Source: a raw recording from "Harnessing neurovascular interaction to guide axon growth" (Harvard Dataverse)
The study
The authors grow microvessels from human brain endothelial cells (hCMEC/D3) and human brain vascular pericytes in a collagen/hyaluronan hydrogel inside a microfluidic device, and test their barrier function. No neurons or axons are described in this assay.

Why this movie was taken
It is one of many barrier-assay recordings, made at several stage positions per device, with or without thrombin. This gel is read from the file name as grown without flow; no thrombin is named. Culture is day 5 per the paper. 4-kDa FITC-dextran is perfused through the gel, outside the vessels; perfusion onset and pump rate are unrecorded. One grey channel (488 nm) shows both GFP pericytes (bright cells) and dextran (diffuse signal); endothelial cells are unlabelled, and places without dye look dark. It is a single confocal plane, 0.82 µm/pixel (about 630 µm across), with 72 frames 60 s apart: frames 1-60 cover 0-59.0 min, frames 61-72 cover 65.4-76.4 min, after a pause. Contrast is fixed (gamma 0.7). Frames are not registered, so gel or focus drift can shift cells or move them out of plane. The field need not contain a lumen.

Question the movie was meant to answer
How does dextran fluorescence change over time outside and inside the microvessels when no thrombin is added?

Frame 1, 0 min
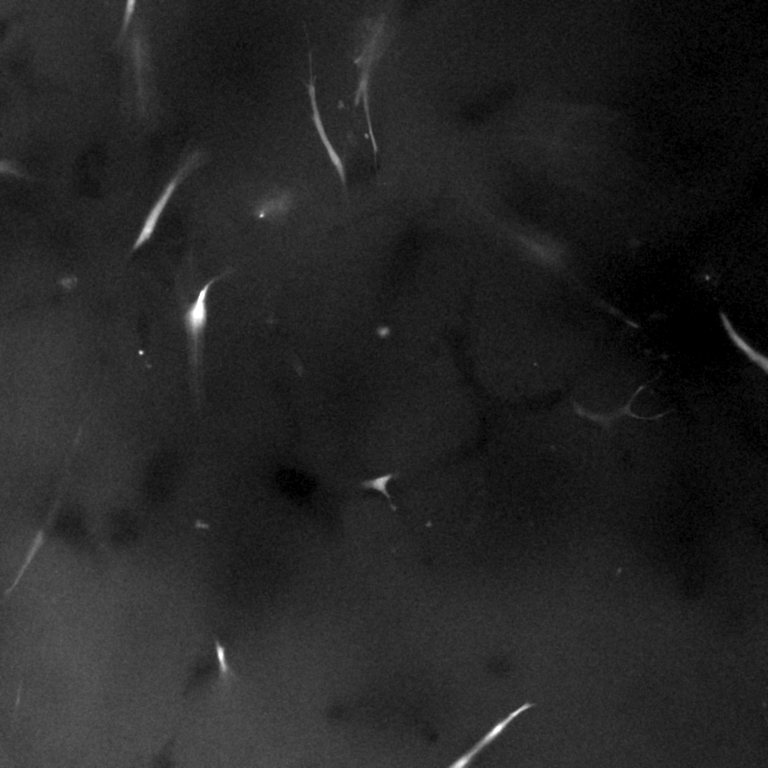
This gel holds two human brain cell types that co-assemble into microvessels: endothelial cells, unlabelled here, which form tubes and seal their borders with tight and adherens junctions, and GFP pericytes, which in brain capillaries lie along the outer wall and support that barrier. The assay loads 4-kDa dextran outside the vessels. A tracer this small should diffuse readily through the hydrated collagen/hyaluronan, so a closed lumen should stay darker than the gel for as long as its junctions restrict passage. With no thrombin named to open those junctions, this recording should report baseline leakiness.

The pericytes are sparse and mostly spindle-shaped, with long tapering processes; one has a bright, swollen cell body, and a few are short and branched, one with hooked processes that may be gripping a curved surface. Dextran has probably begun to enter, because diffuse signal is stronger toward the lower left and bottom and weakest at the upper right, although uneven illumination or autofluorescence could contribute. Faint curved, branching dark bands near the centre, and a compact dark patch below and left of them, exclude signal. They may be endothelial cords or lumens, but cell bodies could also exclude dye, so no barrier can be claimed yet.

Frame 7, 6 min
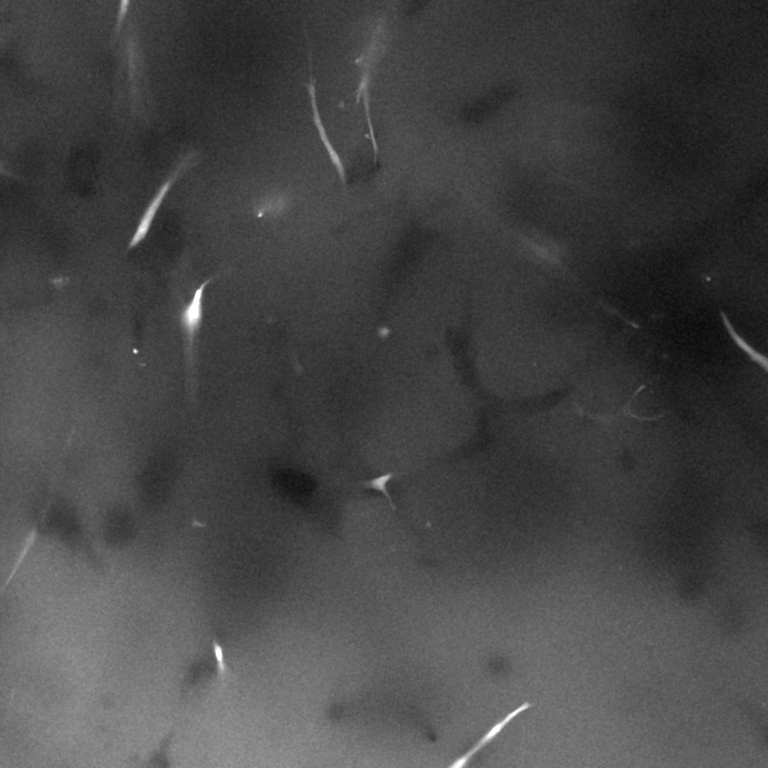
Dextran is now clearly filling the gel: diffuse signal climbs steadily across the field, fastest at the bottom and lower left and slowest at the upper right. This supports the earlier reading that the gradient reflects incoming dye, since fixed autofluorescence or uneven illumination would not keep rising. The tracer is probably diffusing through the hydrated matrix from a source on that side, perhaps helped by slow interstitial flow.

The brighter matrix now reveals the cells that exclude dye. The branching bands near the centre form a connected network roughly 15-20 µm wide, curving around pockets of filled gel, as an endothelial network would. They and the compact patch stay darker than the gel, but solid cords would too, so sealed lumens are unproven. Their own slight brightening could be leakage or out-of-focus dye.

Pericytes on the left shift slightly outward while central ones hold still, suggesting local gel deformation rather than migration. The hooked pericyte fades, probably through lost contrast or focus.

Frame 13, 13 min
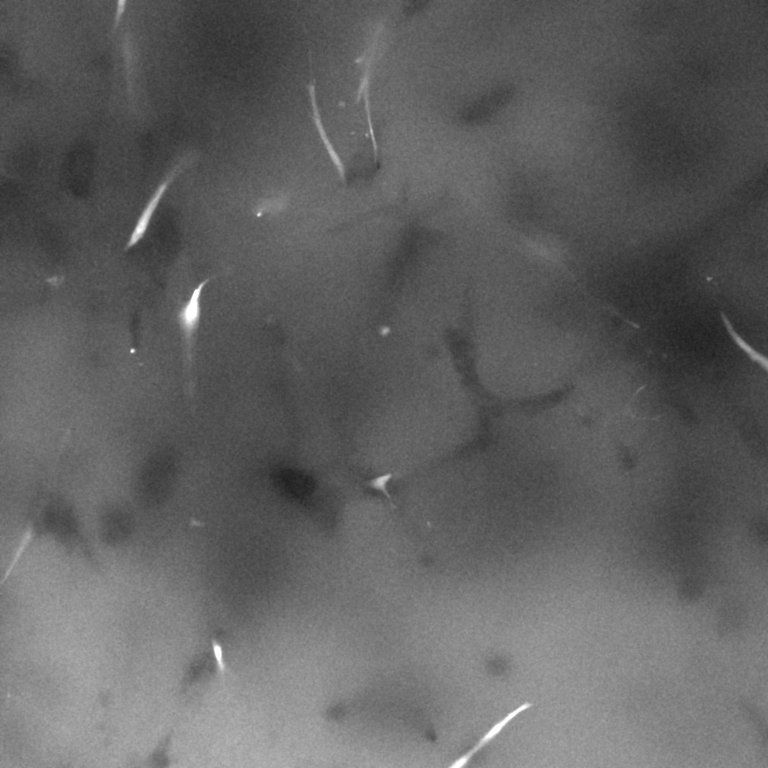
Dextran keeps loading the extravascular gel, and the front has now advanced well into the upper half: matrix at the top centre brightens steadily, though the bottom stays brightest and a pocket on the right still lags. Small dextrans typically diffuse in hydrated gels at roughly 100 µm²/s, enough to spread a few hundred micrometres in this interval, so diffusion alone could account for the pace.

The cell network excludes dye more distinctly because the surrounding matrix brightens faster than it does. Its slow brightening still cannot separate leakage from out-of-focus dye, or a lumen from a solid cord. Broad, blurred dark zones probably mark cells or vessels outside the plane.

Several pericytes lie beside dye-excluding bodies: two long processes end at one dark patch, and a left-hand spindle flanks another. That fits mural contact, but is unproven without an endothelial label. Left-side cells keep edging outward together, again suggesting gel drift. The hooked pericyte fades further, probably from defocus and brighter surroundings.

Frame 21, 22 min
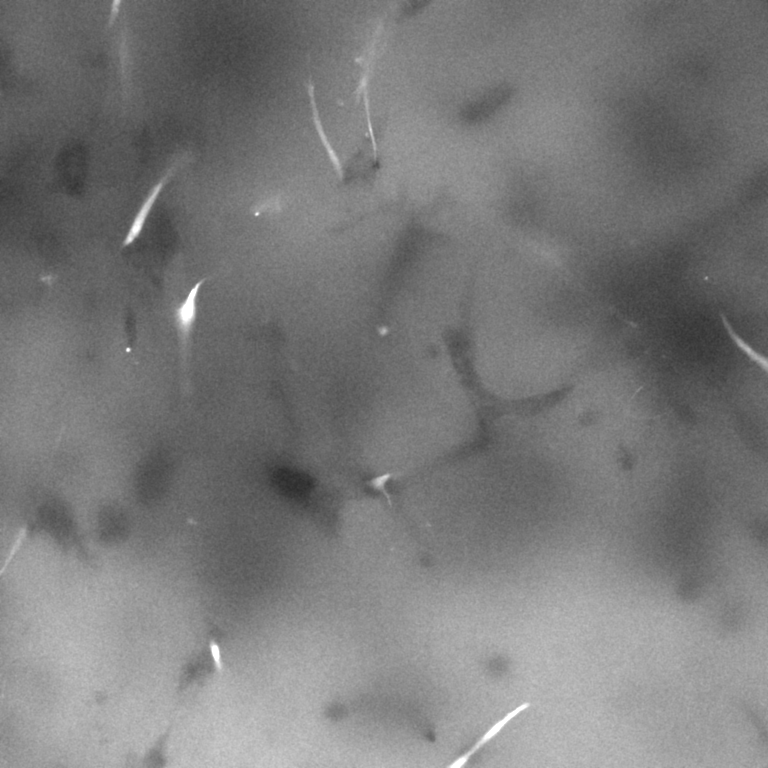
Dextran is still entering quickly but is now evening out across the gel. Every region gains a similar amount over these eight minutes, which is only a fifth to two-fifths more at the bottom but about three-quarters more in the upper right, as expected when diffusion flattens a gradient. The right-hand pocket I described as lagging is better read as a dye-excluding zone, because matrix beyond it has filled while it stays dark. A band runs from it toward the upper right edge, so it could be a larger vessel partly outside the plane.

Exclusion keeps pace with loading. The compact patch remains distinctly dark. The central network brightens too, but its darkest parts stay at roughly 0.6-0.7 of the adjacent gel, and the absolute gap between them widens. Dye equilibrating into the network would have closed that gap. A proportional rise is what thin branches would collect from filled gel above and below the plane, although slow leakage is not excluded.

Left-side pericytes and neighbouring unlabelled bodies shift outward together by 3-5 µm, farther toward the edge, while the centre barely moves. That strengthens gel stretching or swelling over migration. Pericytes flanking dark bodies keep their positions beside them.

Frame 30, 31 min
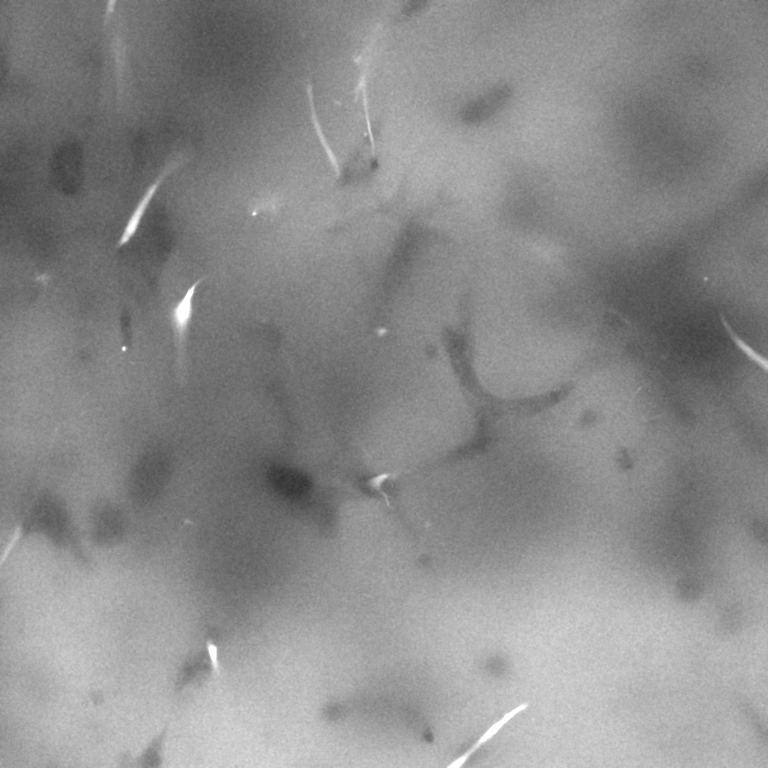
The gel is still taking up dextran, but more slowly, and the gradient keeps flattening. Upper-right and upper-centre gel gains about a quarter to a third, against roughly a tenth to a fifth along the bottom. Dye probably still spreads from the supplied side toward gel that filled later. The lower right has also overtaken the lower left, so the pattern is no longer a simple fall-off from the lower left corner. Broad out-of-plane cell masses, which dextran cannot fill, probably keep the middle and upper left dim.

The cells keep excluding dye. The central network brightens in proportion to the gel around it and stays clearly outlined, which weakens the idea that dye is steadily equilibrating into it. The compact patch also lightens slightly while remaining the darkest sharply bounded body. Since both brighten with the surrounding matrix, out-of-focus dye could explain this as well as slow leakage, and neither is shown to contain a lumen.

Left-hand pericytes and their unlabelled neighbours drift a further 3-4 µm outward while the centre moves 1-2 µm, consistent with continuing gel strain. The hooked pericyte beside the network has almost vanished, and the swollen pericyte's lower process loses its faint far end. Defocus or partial retraction could cause either. No pericyte detaches from its dark neighbour.

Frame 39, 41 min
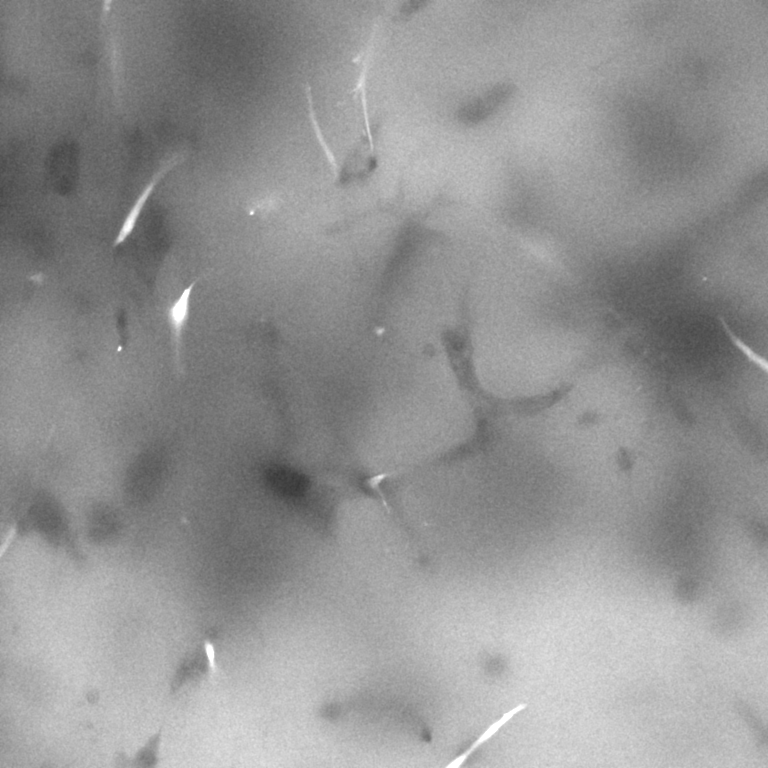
Dextran loading is slowing toward a plateau, and the gel that filled late is still catching up. The upper right gains nearly a fifth and the upper centre about a tenth, while the bottom gains under a tenth, so the gradient continues to flatten. Gel near the source is probably approaching the supply concentration, while broad out-of-plane bodies still exclude dye and help keep the middle dim.

Exclusion holds nearly steady. The compact patch stays darkest, and the branching network keeps its outline and its brightness relative to the gel, so neither equilibrates visibly over these nine minutes. That fits intact membranes or slow junctional passage, but a solid cord would behave the same way. The network's upper arm and the body between the two long pericyte processes now show paler interiors with darker margins. These could be vacuoles, small lumens or matrix enclosed by cells, but a slight focal shift could equally reveal them, so they are not evidence of leakage.

Left-hand pericytes and unlabelled neighbours move another 3-4 µm outward together, while the central network moves less than 1 µm, so gel strain continues. The small branched pericyte between the network and the compact patch grows dimmer and thinner-armed, through defocus or loss of its processes. No pericyte rounds up.

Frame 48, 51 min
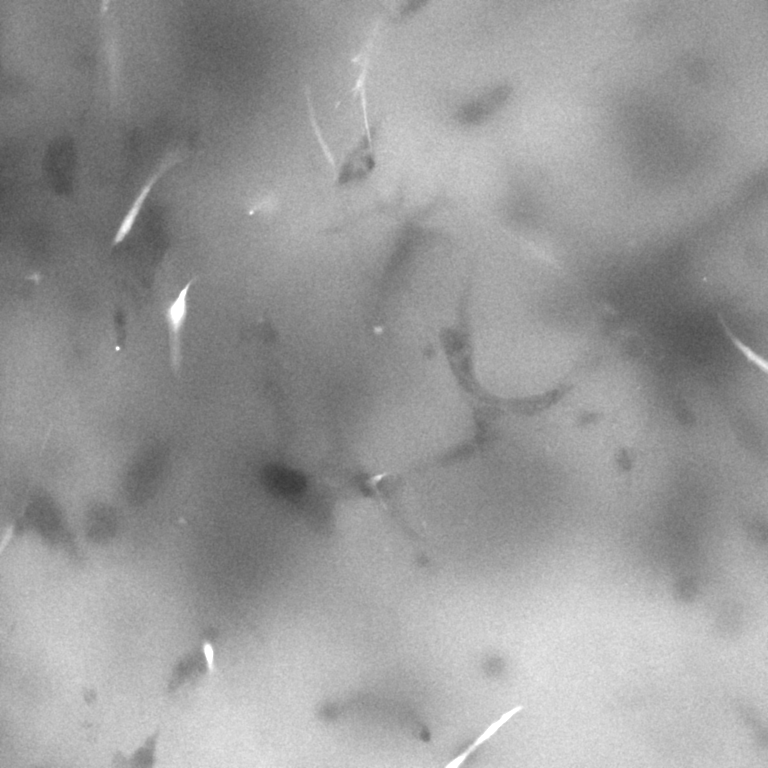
Dextran in the gel is now near a steady level: the matrix gains only a little, slightly more in the upper half than at the bottom. Supply is probably almost balanced by spread through the gel, with out-of-plane bodies still displacing dye in the middle.

The cells hold their exclusion. The compact patch stays darkest, and the central network keeps its outline for another nine minutes without blending into the matrix. This argues against rapid equilibration, but cannot tell a sealed lumen from a solid cord. The body between the two long pericyte processes now shows a clearer dark rim around a mottled, paler interior. Its darkest parts do not brighten although the gel beside it does, so this body is becoming better resolved rather than filling. Because one neighbouring process and the small branched pericyte dim meanwhile, a slow focal shift is likelier than new lumen formation or dye entry.

Left-hand pericytes and unlabelled cells creep only about 1-2 µm farther outward, so gel strain is probably easing. The swollen pericyte's lower process is shorter than before, which either a focal shift or slow retraction could produce. No pericyte rounds up.

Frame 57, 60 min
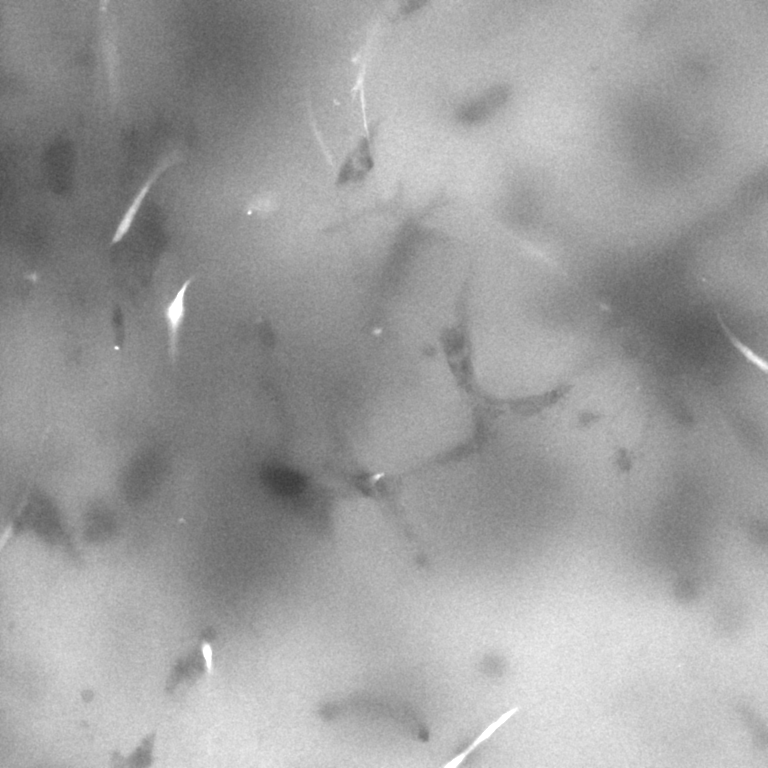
Dextran in the gel is close to its plateau: the matrix brightens by only a few per cent over these nine minutes, and upper-centre gel now matches the lower left, leaving the lower right brightest. Supply and spread look nearly balanced.

The unlabelled cells go on excluding dye. The compact patch remains darkest, and the central network keeps its outline. Its upper arm now shows distinct pale compartments between dark walls. A sealed, dye-free lumen should instead look dark, so these could be vacuoles, small dye-accessible spaces or folds of cell around matrix.

Above the network, a cell's fine branching processes remain visible as thin dark lines in the filled gel. Above and to the right of the network, a short stretch of a fine GFP process comes into view about 30 µm from the stretch of the same line that faded earlier. Meanwhile one long pericyte process, the swollen pericyte's lower process and the small branched pericyte's trailing arm dim. A focal plane drifting through slanted processes would produce both changes, so it is likelier than sprouting, although some retraction cannot be excluded.

Left-hand pericytes shift about another 1-2 µm outward, and the bottom spindle slightly less, consistent with slow residual gel drift. No pericyte visibly rounds up or detaches from its dark neighbour.

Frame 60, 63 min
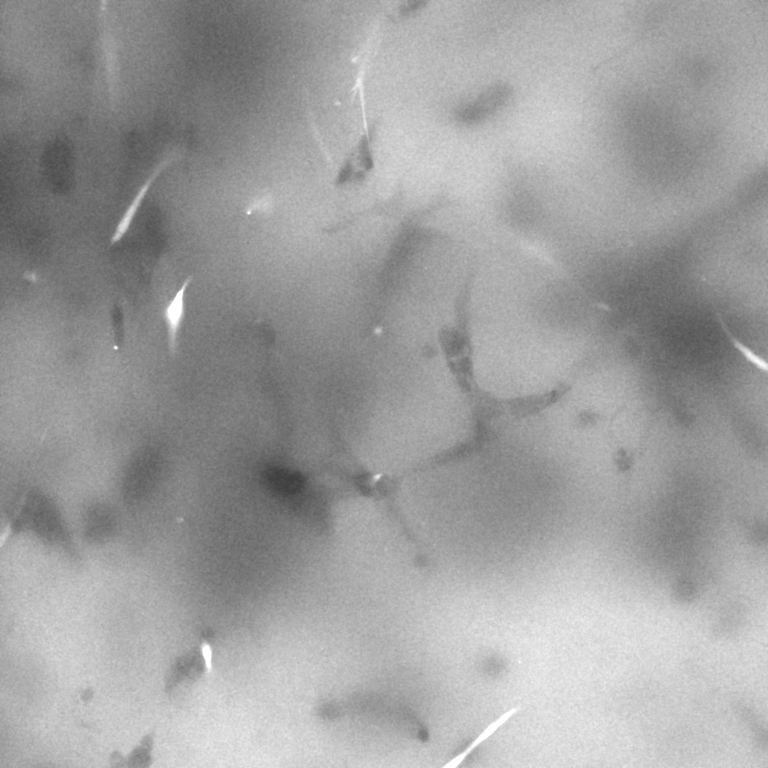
The gel and its cells are close to a steady state over these three minutes. Dextran shows almost no further rise in the matrix and the lower right stays brightest, so supply and spread still look nearly balanced. The compact patch and the central network remain darker than the filled gel around them. That argues against abrupt dye entry, but three minutes is too short to rule out slow leakage.

The network's upper arm keeps its pale compartments and dark walls, and its curved right arm keeps its shape and dark edge, so the cells show no visible remodelling. One of the two long pericyte processes fades slightly, as it has been doing, while its partner stays bright. The swollen pericyte's lower process also continues to shorten. Slow focal drift through slanted processes could explain both, though retraction is not excluded. Pericytes stay beside their dark neighbours, and left-hand cells creep outward by no more than about 1 µm.

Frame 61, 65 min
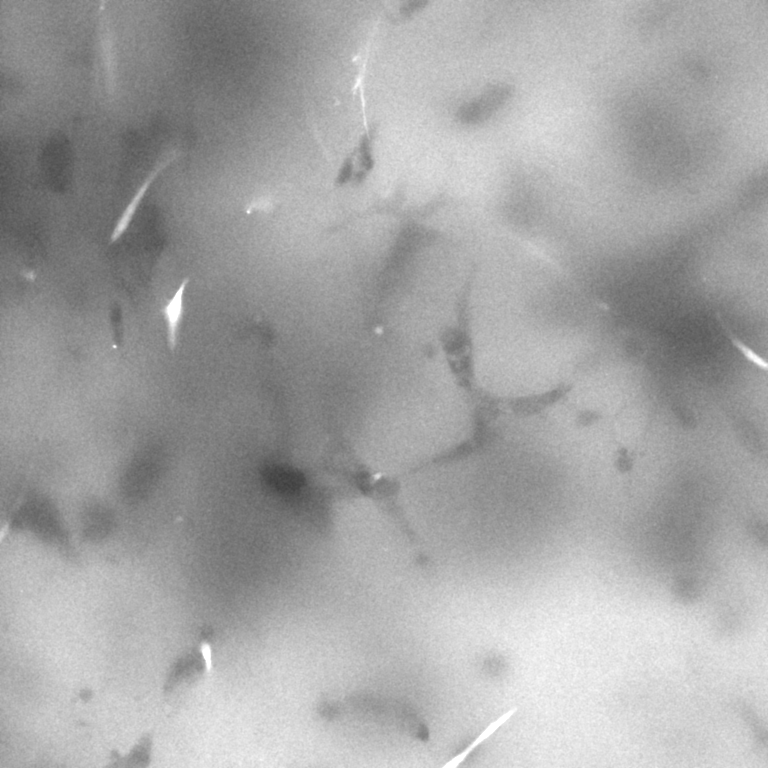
The gel and its cells stay near steady state across the six-minute pause in recording. Dextran in the matrix is about 5% brighter than before it, a little more than the preceding slow rise predicts. Continued loading may account for most of this, but recovery from photobleaching or a brightness change at restart could add to it. The lower right remains brightest. The compact patch and the branching network brighten only in proportion to the gel and continue to exclude dye, with no sudden filling that would suggest a junction or membrane giving way. Slow leakage and solid cords both remain possible.

The network's right arm keeps its curved, dark edge. One long pericyte process fades further while its partner remains sharp, which fits a focal shift better than a general loss of GFP. The upper arm's pale compartments are slightly clearer and still unexplained.

Left-hand pericytes and their unlabelled neighbours move another 1-2 µm outward together while the centre holds, as embedded cells would if the gel were still creeping. None rounds up or detaches from its dark neighbour.

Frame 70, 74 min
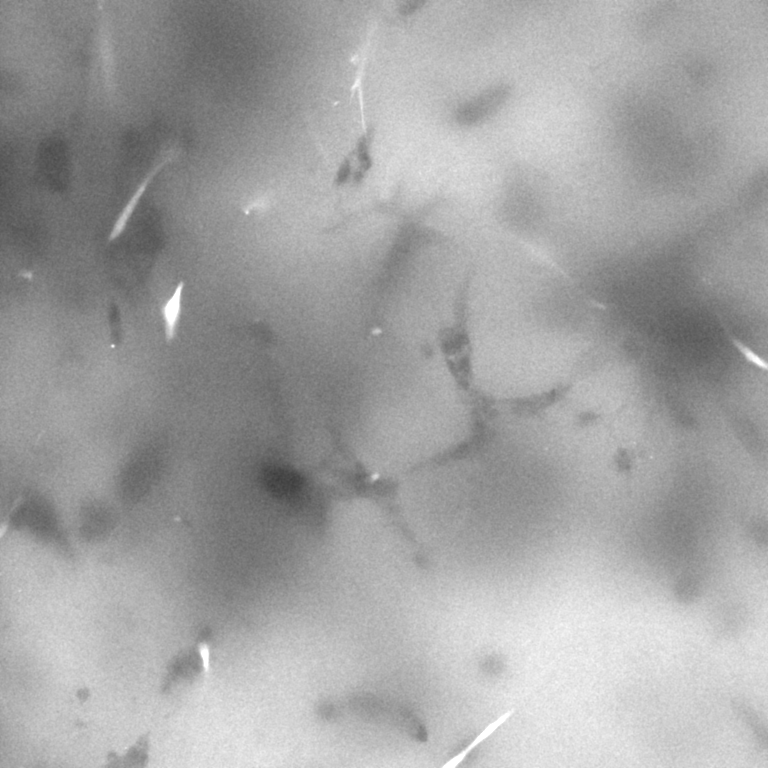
The dextran-loaded gel has reached its plateau over these nine minutes: the matrix does not rise further and even dims by about 1%, which slight photobleaching could cause. The lower right remains brightest, so supply and spread still look balanced. The unlabelled cells continue to exclude dye. The central network keeps its branches and the pale compartments of its upper arm, while the compact patch is still darkest, though softer-edged. No sudden entry suggests a junction or membrane opening, but sealed lumens remain undemonstrated.

Left-hand pericytes move only 1-2 µm outward. Central cells and the bottom spindle move about 1-2 µm in the same direction, while the right-edge pericyte barely moves. The differential stretch of the left side has therefore nearly stopped, leaving mainly a small shared shift of the gel. The swollen pericyte's lower process looks shorter, and the two-lobed dark body beside the small branched pericyte loses definition, while the fine process above and right of the network becomes clearer. These opposing changes favour focal drift over sprouting, though some retraction of the swollen cell remains possible.

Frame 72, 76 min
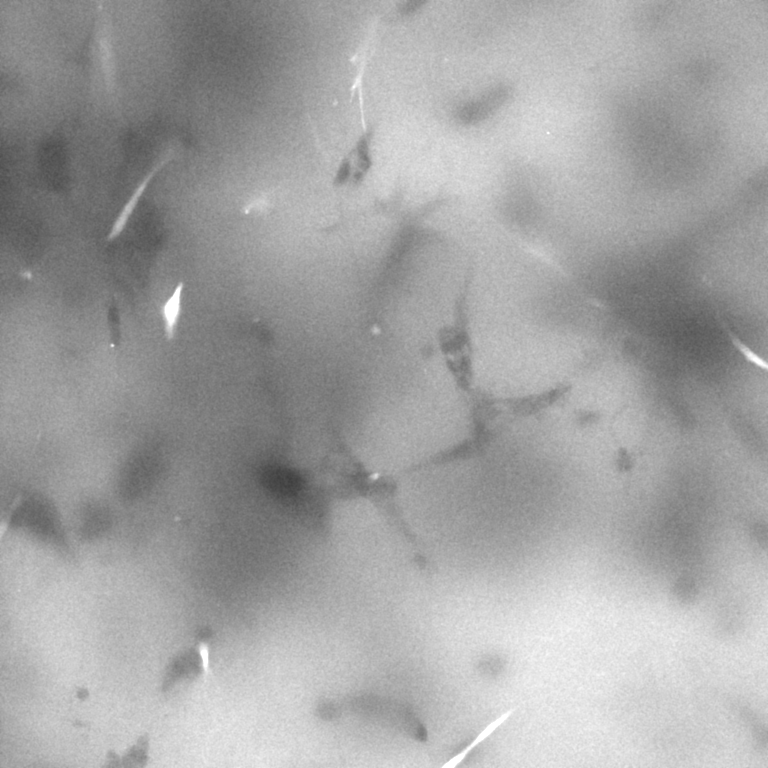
The gel and its cells stay close to steady state over these last two minutes. Dextran in the matrix shows no clear change and the lower right stays brightest, so supply and spread still look nearly balanced. The compact patch, though soft-edged, and the branching network still exclude dye, and the upper arm keeps its pale compartments.

The swollen pericyte's lower process dims further, while the nearly vanished member of the two long pericyte processes becomes slightly clearer again. Opposing changes within two minutes fit a small focal shift better than growth or retraction. Left-hand pericytes move less than 1 µm, and those beside dark bodies stay there.

Over the whole recording, dye filled the matrix without flooding these bodies, and from about 20 min the network kept a nearly constant fraction of the brightness of the gel beside it. That fits intact cells without thrombin, but with no demonstrated lumen, this field cannot distinguish a sealed vessel from a solid cord or measure its leakage.

